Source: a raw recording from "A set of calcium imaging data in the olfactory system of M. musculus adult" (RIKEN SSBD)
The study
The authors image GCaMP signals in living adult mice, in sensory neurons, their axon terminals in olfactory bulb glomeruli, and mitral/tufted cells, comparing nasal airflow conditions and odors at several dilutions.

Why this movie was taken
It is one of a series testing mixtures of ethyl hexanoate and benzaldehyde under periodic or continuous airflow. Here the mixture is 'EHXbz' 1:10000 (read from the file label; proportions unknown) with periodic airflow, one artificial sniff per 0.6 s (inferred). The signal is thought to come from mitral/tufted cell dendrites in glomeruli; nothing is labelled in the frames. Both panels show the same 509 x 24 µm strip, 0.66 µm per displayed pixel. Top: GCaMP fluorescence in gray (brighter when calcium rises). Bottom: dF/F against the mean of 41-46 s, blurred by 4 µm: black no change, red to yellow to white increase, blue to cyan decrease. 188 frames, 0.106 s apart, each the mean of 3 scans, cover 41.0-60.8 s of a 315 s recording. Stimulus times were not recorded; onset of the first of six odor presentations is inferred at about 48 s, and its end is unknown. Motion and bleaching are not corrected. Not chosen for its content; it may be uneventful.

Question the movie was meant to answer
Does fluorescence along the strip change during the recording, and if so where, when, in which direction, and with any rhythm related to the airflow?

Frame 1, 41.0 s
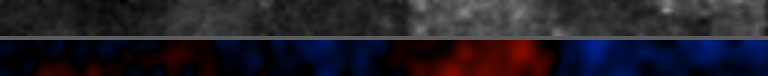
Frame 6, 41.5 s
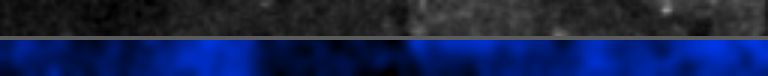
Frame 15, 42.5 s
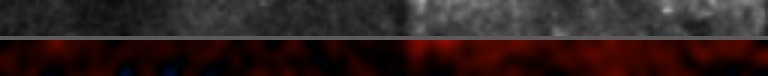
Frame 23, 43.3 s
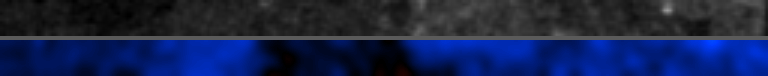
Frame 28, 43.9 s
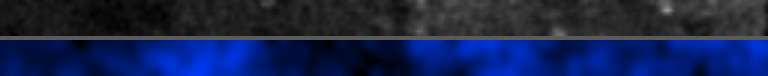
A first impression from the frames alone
The 'weak' glomerulus may be strongly phase-shifted, not merely weakly driven. Frames: this stretch is often slightly raised or near average when all else is low (43.2, 44.4, 53.4 s), below average when the leaders rise (41.0, 44.6, 46.4, 48.2, 59.0, 59.6 s), and clearly raised late in a pulse as the bright glomerulus fades (45.4 s). Its timing looks late by a substantial part of the 0.6 s cycle, more than the neighbour's roughly 50 ms. Inference: it may receive input from sensory neurons responding late in the cycle, or be inhibited by the leaders early in each pulse. A late local signal mixed with in-phase out-of-focus light would partly cancel and look weak.

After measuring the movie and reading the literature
Weak glomerulus lags its neighbours moderately, not oppositely
In 47 of 48 air-pulse cycles from two recordings of the same strip, a faintly pulsing patch of a mouse's olfactory bulb peaked later than its two strongest neighbours, typically by about 60-85 thousandths of a second, a modest delay rather than the opposite timing.

The first reader proposed that the stretch between the dim and bright glomeruli is strongly phase-shifted rather than weakly driven. First, what could not be tested: no sensory-terminal recording, airflow trace, unbinned scans or second animal was available, so the cause of any delay is open.

The delay itself is seen. The stretch pulses at the airflow period, at 16% of its mean against 30-49% in its neighbours. It is later than each of the two leading glomeruli in 47 of 48 cycles, counted in two periodic movies before and after odor. Fits put the delay at 58-86 ms, an eighth of the cycle or so. Relative to the right-hand neighbour C it is later in 42 of 48 cycles, but in this movie after odor in only 8 of 12, and there the difference is not significant. With continuous airflow the 0.6 s rhythm does not stand out in any region; this stretch in file 21 comes closest, at the 93rd percentile of other frequencies.

"Strongly" and "opposite" are not supported. The frames that looked opposite lie on the steep flanks of the cycle, where a modest lag reverses the sign relative to the mean, and C and D are low there too. The cycle average rises while the leaders rise. Synthetic lags of 150 or 300 ms would have been found, and 1 of 48 cycles exceeds 150 ms.

Part of the reader's cancellation idea survives. During odor the stretch gains about 3 units while the bright leader gains over 120 and the dim one under 40. If that gain is all stray light, the true delay is 79-85 ms for light from the bright leader, or 101-104 ms for light from the dim one. Doubling the dim leader's share gives about 140 ms. Light from sources outside the plane is not bounded.

Inhibition by the leaders is not favoured, since the stretch rises with them, and its delay stays when the dim leader is nearly silent; the bright one was then enhanced, so its inhibition is untested. But in 2 of 2 continuous movies the stretch is brighter and irregularly active compared with 2 of 2 periodic ones, so pulsed flow may hold it down. Slower calcium or another cell mix remains possible.

The nearest paper opened, PMC7378796, already shows variable sniff phase in sensory terminals and mitral/tufted cells; glomerulus-specific odor latencies are also published. What is left is one example, in one strip of presumably one animal. The probable source paper, known by title only, could not be read.

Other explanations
(a) A larger hidden shift, partly cancelled by in-phase stray light (the reader's idea): about 0.25 that the true local lag exceeds about 100 ms, and about 0.07 that it reaches a quarter cycle. During odor W gains only 2.9-3.4 units (B 122-125, A 37-39). If all of this is leak from B, the corrected lag is 79-85 ms; if all is leak from A, 101-104 ms. Doubling those leaks, allowing for concurrent suppression of W, gives 87-94 and 140-143 ms. Subtracting the whole dark gap gives 119-126 ms. Out-of-plane light from sources not driven by odor is not bounded. So some cancellation is possible; antiphase is not needed.

(b) Inhibition by the leaders early in each pulse: about 0.15 as the main cause. For: W is dimmer under pulsed than continuous flow in 2 vs 2 movies, alternating order. Against: W rises with the leaders, its minimum precedes their peak, and its lag stays with A nearly silent, though B was then enhanced, so inhibition from B is not tested.

(c) Slower calcium kinetics or another cell mix, overlapping with the best explanation: about 0.25. For: minimum-to-maximum 0.327 s in W vs 0.252 s in B in file 22. Against: 0.275 vs 0.247 s in main, and W's minimum is also late.

(d) Noise, scan order, motion: below 0.03.

(e) Purely in-phase weak drive relative to A and B: rejected. Relative to C in main after odor it is not rejected.

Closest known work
Nearest that was opened: PMC7378796 (passages): sniff-locked GCaMP6f in sensory terminals and mitral/tufted cells without applied odor; locking is near universal in anesthetized mice, sensory-terminal timing is variable, mitral cells peak later than tufted cells. Same: variable sniff phase in calcium. Differs: natural breathing. Left as new: only this one example, a weak glomerulus 58-86 ms behind two adjacent leaders, brighter under continuous flow.
PMC6597857 (passages): artificial inhalation, latencies glomerulus- and odor-specific and more diverse in output cells. Differs: odor-driven, 0.25 Hz; clean air excited 1 of 72 sensory-input glomeruli.
PMC6397951 (passages): juxtaglomerular odor latencies spread over about 150 ms, narrow within a glomerulus. Differs: interneurons, odor-evoked.
PMC9008203 (passages): review, background only.
Iwata et al. 2017: probable source, not in the open collection, not opened.

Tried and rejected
Antiphase: rejected by the harmonic fit with synthetic controls and by cycle counts (1 of 48 beyond 150 ms). Correction to my first draft: it bounded stray light from B only; leak from A allows a corrected lag of 101-104 ms, not 81 ms. Dark gap as neuropil estimate: poor, as it sits next to bright B.

Could processing produce it? Averaging 3 scans lowers amplitude equally everywhere and adds the same delay to every region; 0.106 s steps sample 17 phases of the 0.6 s cycle. Averaging over the strip's height does not shift time. The lag profile along x is not monotonic, so scan order cannot make it. The dF/F baseline shifts the zero line and so helps make flank frames look opposite, but fits used the gray panel. The excerpt is 20 of 315 s with 1 of 6 presentations; persistence beyond it is unknown. A fifth movie (file 20) was not available; unbinned scans were not available.

